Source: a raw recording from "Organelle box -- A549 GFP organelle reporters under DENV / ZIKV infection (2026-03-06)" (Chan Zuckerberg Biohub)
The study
Live A549 human lung adenocarcinoma cells, each well carrying one GFP-tagged organelle marker, were imaged in 3D every 6 h on a spinning-disk confocal. Conditions were Dengue virus, Zika virus and two uninfected replicate wells. The collection lets organelle appearance and cell state be compared across these conditions over time.

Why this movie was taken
It is one field of uninfected control well A5, one of 18 uninfected fields with this marker (wells A5 and B5); no virus was added. Left panel: GFP-tagged ATP1B3, a plasma membrane marker, as the archive's maximum projection, which may not span the cells' full depth; gamma 0.7, fixed contrast, and the brightest parts can saturate. Right panel: label-free phase of the same field, one plane, reconstructed from brightfield. Both panels are grey, at 0.353 µm per pixel. There are only 4 frames, at 0, 6, 12 and 18 h after the first, so cells can move, divide or detach unseen between frames. Bleaching, drift and focus are uncorrected. No nuclear or infection channel is shown. The field was not chosen for any event and may be uneventful.

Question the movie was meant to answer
Without virus, do the distribution and brightness of the ATP1B3 signal, and the number, shape and arrangement of the cells, change or stay the same over 18 h?

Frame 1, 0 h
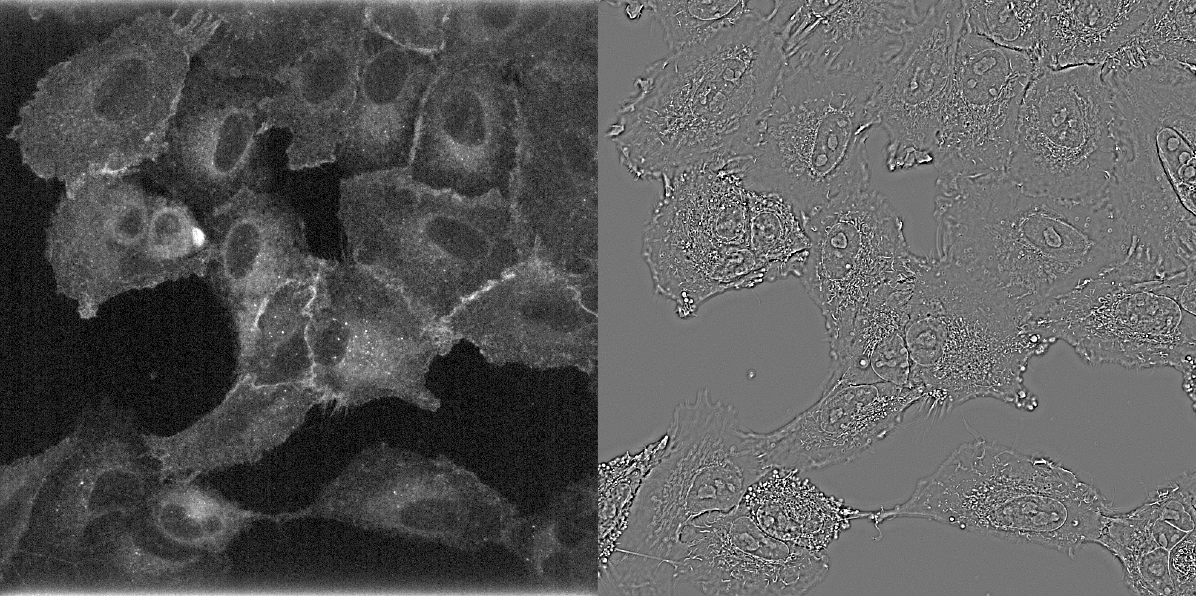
These A549 lung carcinoma cells carry GFP on ATP1B3, the β3 subunit of the Na⁺/K⁺-ATPase. From other work, a β subunit pairs with a catalytic α subunit in the ER, helping it fold and reach the surface, where the pump exports three Na⁺ for two K⁺ per ATP and so maintains ion gradients and cell volume. With no virus added, the field tests whether the marker's distribution and the cells themselves hold steady over 18 h, giving a baseline for the infected wells.

At 0 h the cells form a subconfluent, flat, well-spread sheet with open gaps. ATP1B3 lines many cell–cell contacts, where two adjoining membranes seen edge-on add their signal, and it continues into ruffled free margins and fine spikes. It also covers cell bodies diffusely, brightens around dark nuclei and marks scattered puncta, probably newly made protein in the ER and Golgi plus endocytic or secretory vesicles. Phase shows intact nuclei with nucleoli and granular cytoplasm, and I see no clearly mitotic cell. One compact, granular cell near the lower gap is joined to a neighbour by a thin process, perhaps a retraction fibre or a remnant of division. The intense spot beside a ringed nucleus could be a membrane bleb, an aggregate or adherent debris.

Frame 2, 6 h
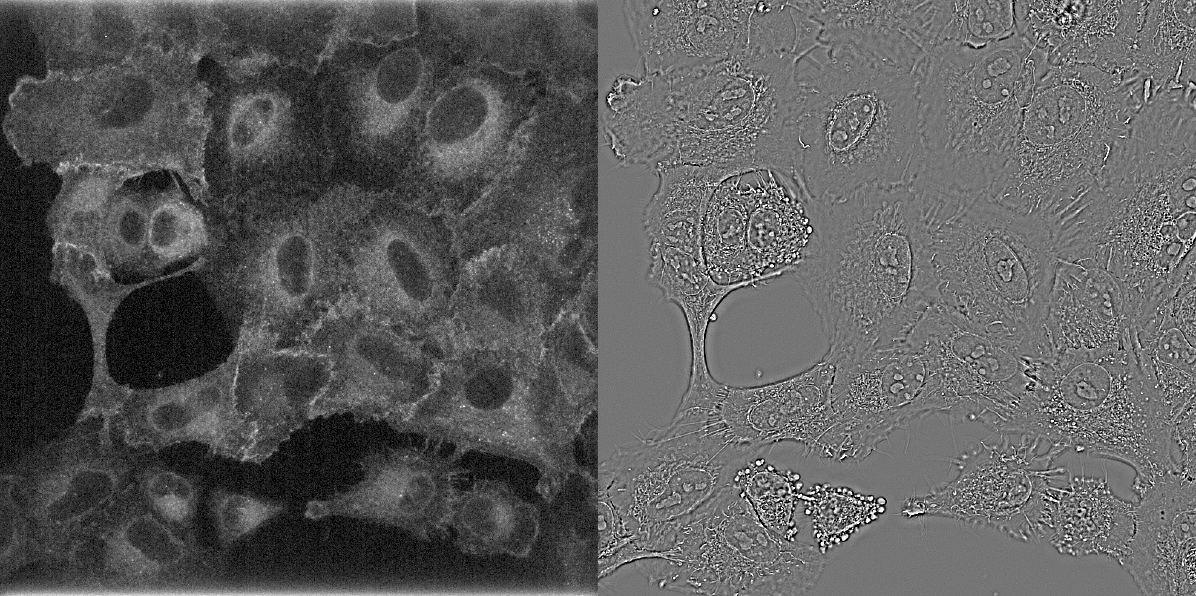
The uninfected cells have rearranged as a motile epithelial sheet. They have spread and closed the small gap between the upper and central cells, so bare substrate falls from about 25% of the field to 15%. The larger gap is now split by a long, thin strand from a cell beside it, which fences off a rounded hole. At 0 h that cell's tip stopped about 30 µm short of the lamella below, so the cells must first have met, probably by protrusion from one or both, before tension thinned the bridge.

The spread cell that flanked the two adjoining nuclei has probably divided: two smaller cells, separated by an ATP1B3-lined border, now stand beside the pair where it showed one nucleus. The paired nuclei have pulled in, leaving a dark rim. A phase boundary between them, already visible at 0 h, and the brighter ATP1B3 around one favour two close cells over a binucleate one. The intense spot there is gone, favouring a transient bleb or loose debris.

Near the lower gap, two compact granular cells, joined by a thin beaded thread, lie where one was seen. Each has an ATP1B3 patch beside its nucleus, as the single cell did. Division is the likelier reading, though no mitosis was caught. The process to the neighbour has broken or retracted, leaving a blunt tip.

ATP1B3 still marks contacts, margins and perinuclear membranes. Its brightest lines are about 12% weaker, probably because junctions were remodelled or membranes overlap, though focus could contribute.

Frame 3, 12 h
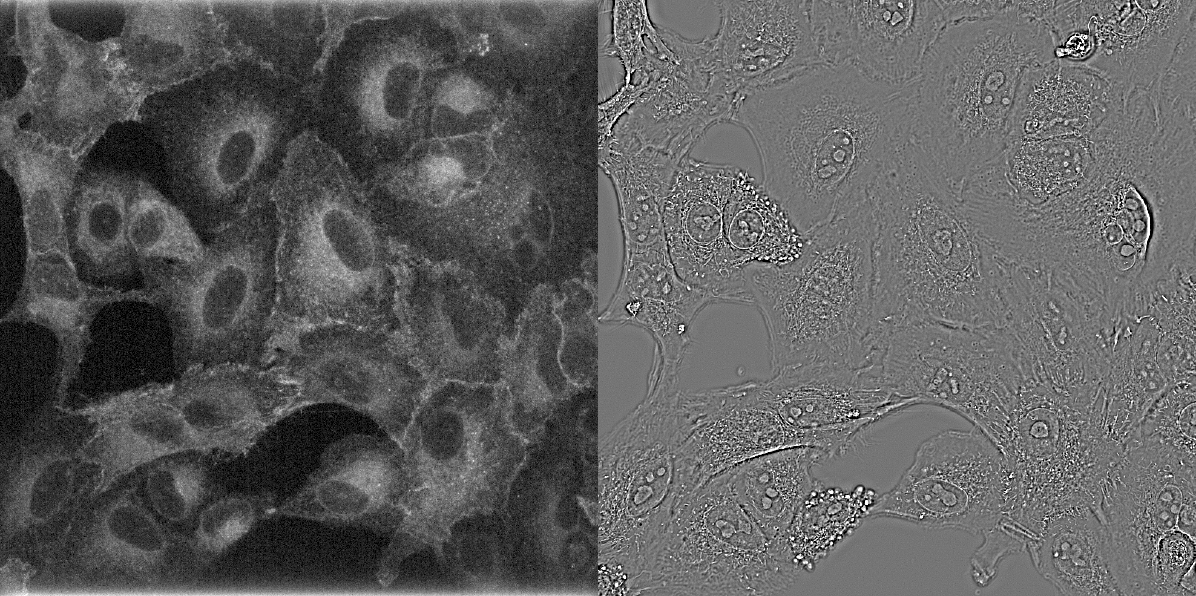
The uninfected sheet keeps remodelling and filling its gaps, with bare substrate down to about 9% of the field. Several central cells have moved about 15–20 µm in different directions, after allowing for a field-wide shift of about 7 µm shown by a speck on the bare substrate. The cell bordering the rounded hole moved toward it, and the hole shrank by about 30%, from roughly 1,300 to 930 µm². Probably crawling and junctional tension share the work. The strand still bridges to the cell below, and the two smaller cells at its upper end remain stacked, with ATP1B3 along their border. A gap has reopened above the compact pair. The phase boundary between the pair's nuclei persists, with a cleft between their cell bodies in ATP1B3, further favouring two adjoining cells.

In the upper right, two smaller, abutting cells lie where one large nucleus was seen, each with a bright ATP1B3 patch beside its nucleus, perhaps Golgi-rich. They are probably daughters, although mitosis went unseen. Nearby, a small, dense rounded body with ATP1B3 at its rim may be a dying cell or debris.

Near the lower gap, one granular cell has apparently flattened; the other stays compact and touches a process from the advancing neighbour, so that contact has re-formed and now divides the gap. ATP1B3 still marks contacts, margins and perinuclear membranes, with no field-wide redistribution.

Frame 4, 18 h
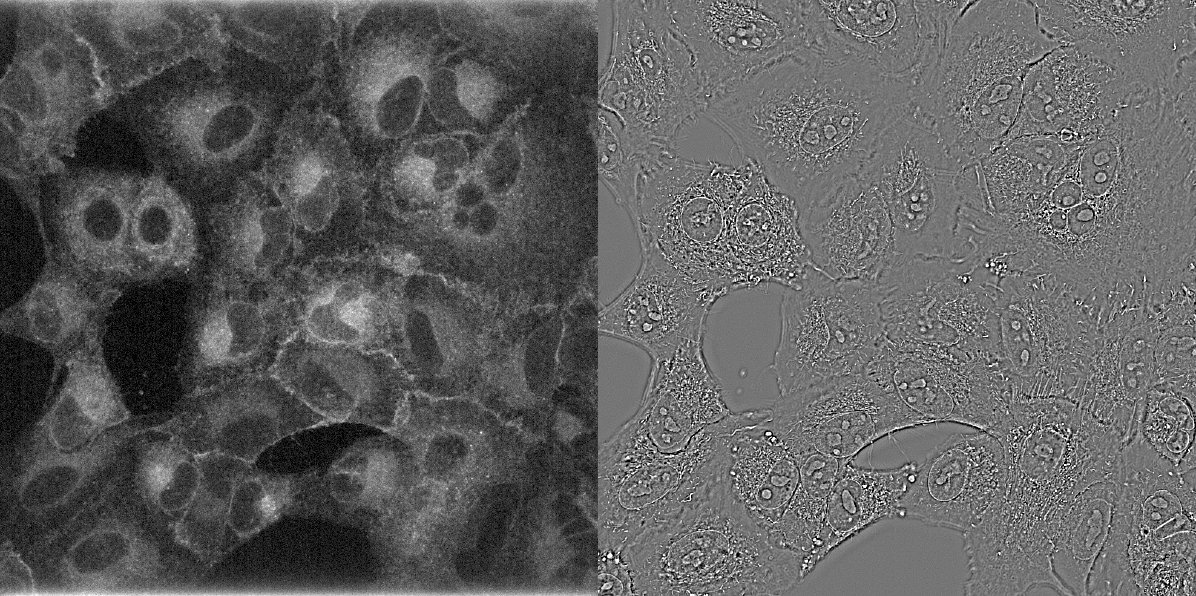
The uninfected cells have probably kept proliferating while they remodel. Where two large, single-nucleus cells lay in the centre at 12 h, four smaller cells now sit, as expected if both divided, though mitosis again went unseen and crawling could have brought some in. Most carry a compact ATP1B3 patch pressed against an indented nucleus, like the suspected daughters in the upper right and by the lower gap, which still have theirs. This suggests a Golgi or recycling-endosome cluster near the centrosome, perhaps made more conspicuous by the cells' smaller, thicker shape.

Gap filling has nearly stalled: bare substrate is about 8% of the field, and the rounded hole has stopped shrinking. Two cell bodies now occupy the strand's course; the stacked cells may have moved down it, or a cell may have crawled in from the sheet below. The pair has re-spread and the boundary between its nuclei is less distinct, so binucleation cannot be excluded, although the earlier boundary favours two cells. The compact granular cell has flattened and broadened the contact that divides the lower gap. A wedge-shaped cell with its own nucleus now sits between it and its probable sister, having divided from one of them or squeezed in.

In the upper right, the cell with several unequal nuclei has moved further into view. It lay at the field's edge at 0 and 6 h, already with several separately outlined nuclei at 6 h, so it probably reflects a faulty division before that. ATP1B3 still marks many contacts; its clearest change is local perinuclear concentration.

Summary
ATP1B3 is the β3 subunit of the Na⁺/K⁺-ATPase. From other work, β subunits help the catalytic α subunit fold and reach the surface, where the pump maintains ion gradients and cell volume [PMC8192048]. Here the marker reports both plasma membrane and internal membranes, probably secretory and endocytic.

At 0 h, flat A549 cells form a loose sheet, with ATP1B3 along contacts, free margins and nuclear surroundings. By 6 h the cells have spread and closed a small central gap, and a strand from one cell has fenced off a rounded hole in a larger gap. Two sets of smaller, probably newly divided cells have appeared, one beside the paired nuclei and one near the lower gap, where a process has lost its contact. By 12 h the hole has narrowed, the contact has re-formed, and two more probable daughters lie in the upper right. By 18 h four smaller central cells lie where two larger ones were, most with a bright perinuclear patch, and a compact granular cell has flattened. Migration, junction remodelling and probable division thus reshape the sheet together, without obvious widespread death.

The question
The movie answers it partly. ATP1B3 stays at contacts, margins and perinuclear membranes in all four frames, with no field-wide redistribution. Locally it changes: the brightest contact lines weaken by about 12% from 0 to 6 h and then hold level, a first-interval dip also seen in two fields of the other uninfected well. Compact perinuclear patches, present in the granular cell by the lower gap from 0 h, become common at 12 and especially 18 h. Mean brightness over covered area rises only about 10% in 18 h; those two other fields moved about 10% in opposite directions, and bleaching and focus are uncorrected, so no biological trend is shown. Cell arrangement clearly changes in every interval. Bare substrate falls from about 25% to 15%, 9% and 8% of the field, and a hand count of cells rises from about 26 to 36, uncertain at the edges. Many central cells are smaller at 18 h. Division is the probable main cause, but no mitosis was caught and cells could enter the field. One field cannot define the uninfected baseline; the other 17 are needed.

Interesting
First, probable daughters repeatedly carry an ATP1B3 patch beside the nucleus, near the lower gap from 6 h, in the upper right from 12 h and in the centre at 18 h. From other work, the Golgi disperses in mitosis and re-forms in each daughter, often close to the centrosome [PMC8834581]. The patch could be Golgi or recycling endosomes, or simply thicker cytoplasm in projection. I am moderately confident that the concentration is real, less so of its identity. Golgi, Rab11 and centrosome labels with full z-stacks, plus imaging every 10 min, would test it.

Second, paired nuclei persist on the left throughout, and a cell with several unequal nuclei enters from the right edge, where it was partly visible from 0 h. A boundary between the paired nuclei at 0, 6 and 12 h favours two close cells. Failed cytokinesis or missegregation could explain the other, and I am fairly sure that it is multinucleated. DNA and membrane labels with lineage tracking would tell.

Third, cells border the lower gap with smooth, concave edges at 12 and 18 h, where spiky margins were seen at 0 h. In other epithelia, concave gap edges close by a purse-string-like movement and convex ones by crawling [PMC12527913]. Contractile actomyosin arcs may hold these edges under tension; this is a guess. F-actin and myosin imaging, laser cutting or blebbistatin would test it.

